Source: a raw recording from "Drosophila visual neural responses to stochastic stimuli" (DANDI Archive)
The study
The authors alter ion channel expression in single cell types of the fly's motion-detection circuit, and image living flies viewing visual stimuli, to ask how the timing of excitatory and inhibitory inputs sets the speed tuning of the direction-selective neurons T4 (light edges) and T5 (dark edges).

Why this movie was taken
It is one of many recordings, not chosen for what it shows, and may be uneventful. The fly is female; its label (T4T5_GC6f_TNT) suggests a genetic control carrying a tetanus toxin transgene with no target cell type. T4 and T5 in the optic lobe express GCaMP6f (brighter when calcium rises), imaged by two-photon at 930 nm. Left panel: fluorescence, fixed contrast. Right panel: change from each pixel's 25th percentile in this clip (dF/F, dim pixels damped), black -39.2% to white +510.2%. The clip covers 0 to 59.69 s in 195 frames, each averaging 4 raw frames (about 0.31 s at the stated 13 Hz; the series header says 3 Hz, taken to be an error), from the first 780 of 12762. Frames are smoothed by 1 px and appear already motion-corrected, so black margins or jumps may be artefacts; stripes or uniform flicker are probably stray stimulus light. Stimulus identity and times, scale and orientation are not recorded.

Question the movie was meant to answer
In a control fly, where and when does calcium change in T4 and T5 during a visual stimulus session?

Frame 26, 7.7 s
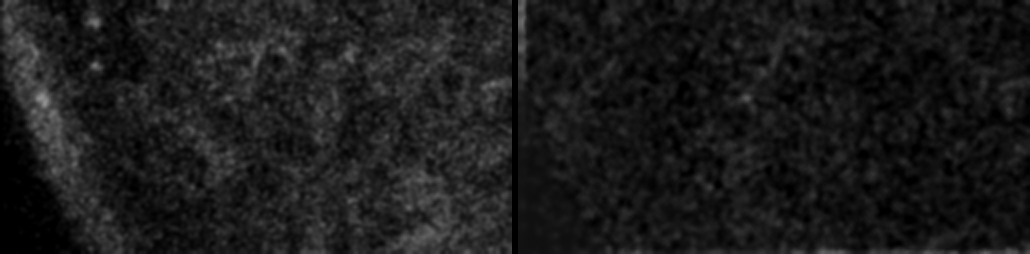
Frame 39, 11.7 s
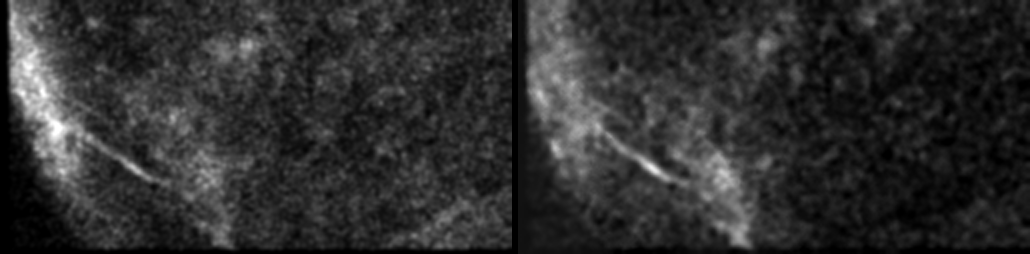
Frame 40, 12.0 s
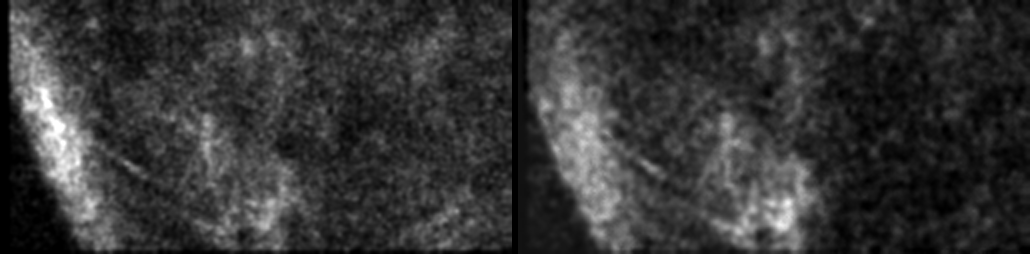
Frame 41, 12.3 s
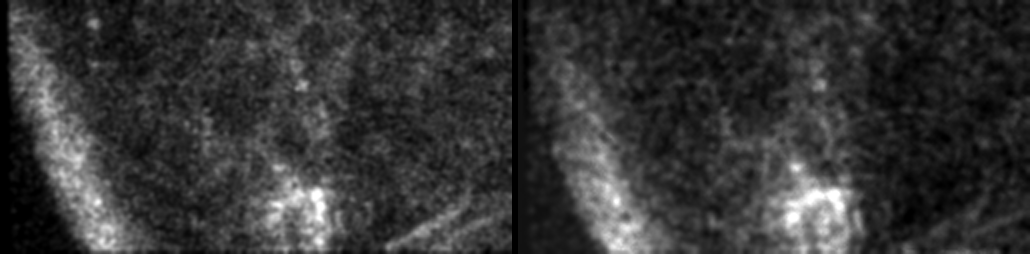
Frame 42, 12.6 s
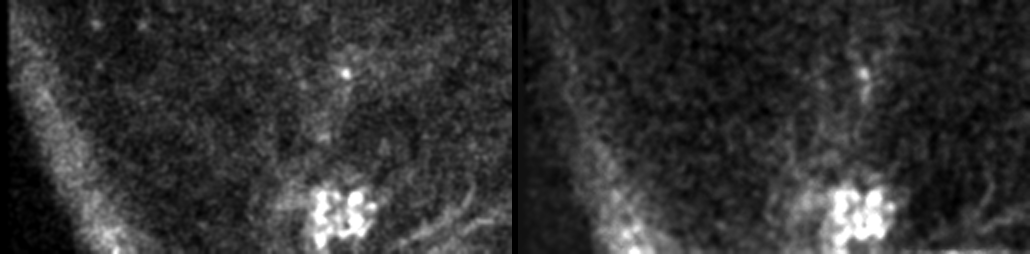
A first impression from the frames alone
Two complementary sets of T4/T5 neurites alternate as the visible structures between waves, switching with each strip-crossing or strip-silent wave. Seen: a small spot recurs at one fixed place at 4.9-6.8, 27.1-32.3 and 49.2-52.6 s, and is not evident at 15-22 or 37-44 s. The straight neurite beside the strip and a thin far-neuropil neurite are also seen at 27-30 and 51-54 s. A different fixed spot beside the strip landmarks, with the far-limit band, is seen at 13.5-23.7 and 37-44 s and is weak or absent in the first set of periods. The second set follows the strip-crossing waves and the first follows the strip-silent ones. The notes treated the thin neurites mainly as focus changes and only the far-limit flicker as a state. Inference: the screen may stay at one luminance after a light edge and the other after a dark edge, so each state holds different neurites, perhaps T4 or T5, at slightly raised calcium. The main rival is a small depth shift that alternates with the stimulus; the changing look of the far fibre bundle keeps this open.

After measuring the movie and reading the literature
Different fly neurites glow under bright and dark
In one fly, between the moving waves of activity, one set of motion-neuron branches looks brighter when the screen appears dark and another when it appears bright, over five periods; a small shift in focus has not been fully ruled out.

What decides between calcium and focus cannot be tested here: there is no structural channel, no stimulus log, no separate T4 or T5 label, and only 780 of 12762 raw frames. What follows is one fly and five quiet periods.

Between its waves of calcium the fly's image is not one image but two. Of 55 structures picked from one bright and one dark period, 51 kept their sign in the three held-out periods; same-state controls stayed near chance. Bright-minus-dark maps from independent periods correlate at 0.50 against a null of -0.06. A spot right of centre is brighter in all three dark periods (175, 233, 184 against 42 and 74). The thin far neurite is clear in two of three, and the straight neurite barely alternates and mostly flashes with the waves.

The reader guessed that the screen holds one luminance after each edge. Stray light in the dark corner supports this: it rises at 11.4 and 34.8 s and falls at 22.8 and 46.8 s, on a schedule shared by four of six flies. Strip-crossing waves come with the rise, strip-silent ones as or after the fall. That these are T4 answering light edges and T5 dark edges is inferred from anatomy. Assigning the quiet sets to T5 and T4 is untested.

Depth is the serious rival. Landmarks keep their size, strip and landmark texture do not follow state, members of the dark set switch up to three seconds apart, and they do not fluctuate together. Yet the fibre bundle also changes and landmarks may be blind to depth. The main spot also fades before the screen brightens, so this is not a steady plateau; a slow local stimulus remains possible. In five other movies the local pattern is weak in two, absent in one and untestable in two.

Processing is an unlikely source. Averaging four frames and smoothing by one pixel cannot create alternating local spots, saturation touches 0.03% of pixels, and stray light is too smooth and has the wrong sign for the dark set. Motion correction works only in plane, so it cannot exclude depth. The excerpt limits the count to about 2.5 cycles.

Sustained luminance signals are known upstream, nearest in Tm9, an input of T5 (PMC8371135), also in L1 and L3 (PMC8967382) and Mi1 (PMC13211874), where T4/T5 themselves hardly respond to flashes. Seconds-long calcium in a few T4/T5 processes would be a modest extension. The source paper could not be opened.

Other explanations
1. Depth shift, tilt or deformation locked to the stimulus (about 20-25%). For: the changed look of the fibre bundle, and landmarks lying along the optical axis would be blind to depth. Against: asynchronous members, no shared fluctuation within periods, landmarks and strip texture not following state. In-plane shift does not follow the gauge (r 0.06, -0.05), but this says nothing direct about depth.
2. Stray light alone: rejected for the spots. It adds about 10-16 smooth units, while spot 1 gains about 100-190 in the dark state with local background removed. It does add to the raw far band and perhaps the strip.
3. A slow or local stimulus, or slow decay after the edge, in place of a steady state (about 10-15%). Spot 1 lasts about 3-7 s at half height and ends early, which fits this better than a plateau. Stimulus content between waves is not recorded.
4. Noise or registration error: rejected by held-out replication.

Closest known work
Nearest: PMC8371135 (opened, passages). Tm9, a T5 input, responds to full-field OFF with sustained kinetics and falls with ON; Tm9 and T5 responses correlate for static stimuli. Same: a sustained dark signal on the T5 route. Left as new: sparse T4/T5 processes of two opposite sets visible between edges, if the calcium reading holds.
PMC8967382 (opened, passages): L3 and L1 hold sustained calcium that rises as the screen darkens. Differs: first-order neurons.
PMC13211874 (opened, passages): Mi1, a T4 input, keeps a sustained ON plateau, but control T4/T5 hardly respond to full-field flashes, which speaks against a strong tonic T4/T5 signal.
PMC6917495 (opened, passages): persistent, offset hyperpolarization in T5 voltage; not steady-luminance calcium.
PMC5582866 (opened, passages): T4/T5 calcium with responses baseline-subtracted, which would hide this.

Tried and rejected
Straight neurite as a strong set-1 member: small effect, dominated by wave flashes. Whole-strip image correlation as a depth measure: dominated by coarse shape, so replaced by regional replication. Landmarks as a depth gauge: weak, with no positive control for a known depth shift. Anti-depth co-fluctuation test: 46 frames, would miss a slow step shared by all members. Quiet periods were chosen after looking at the traces, to avoid waves; the held-out test limits but does not remove this. First shift estimate failed for a software reason. Whole-session test not possible.

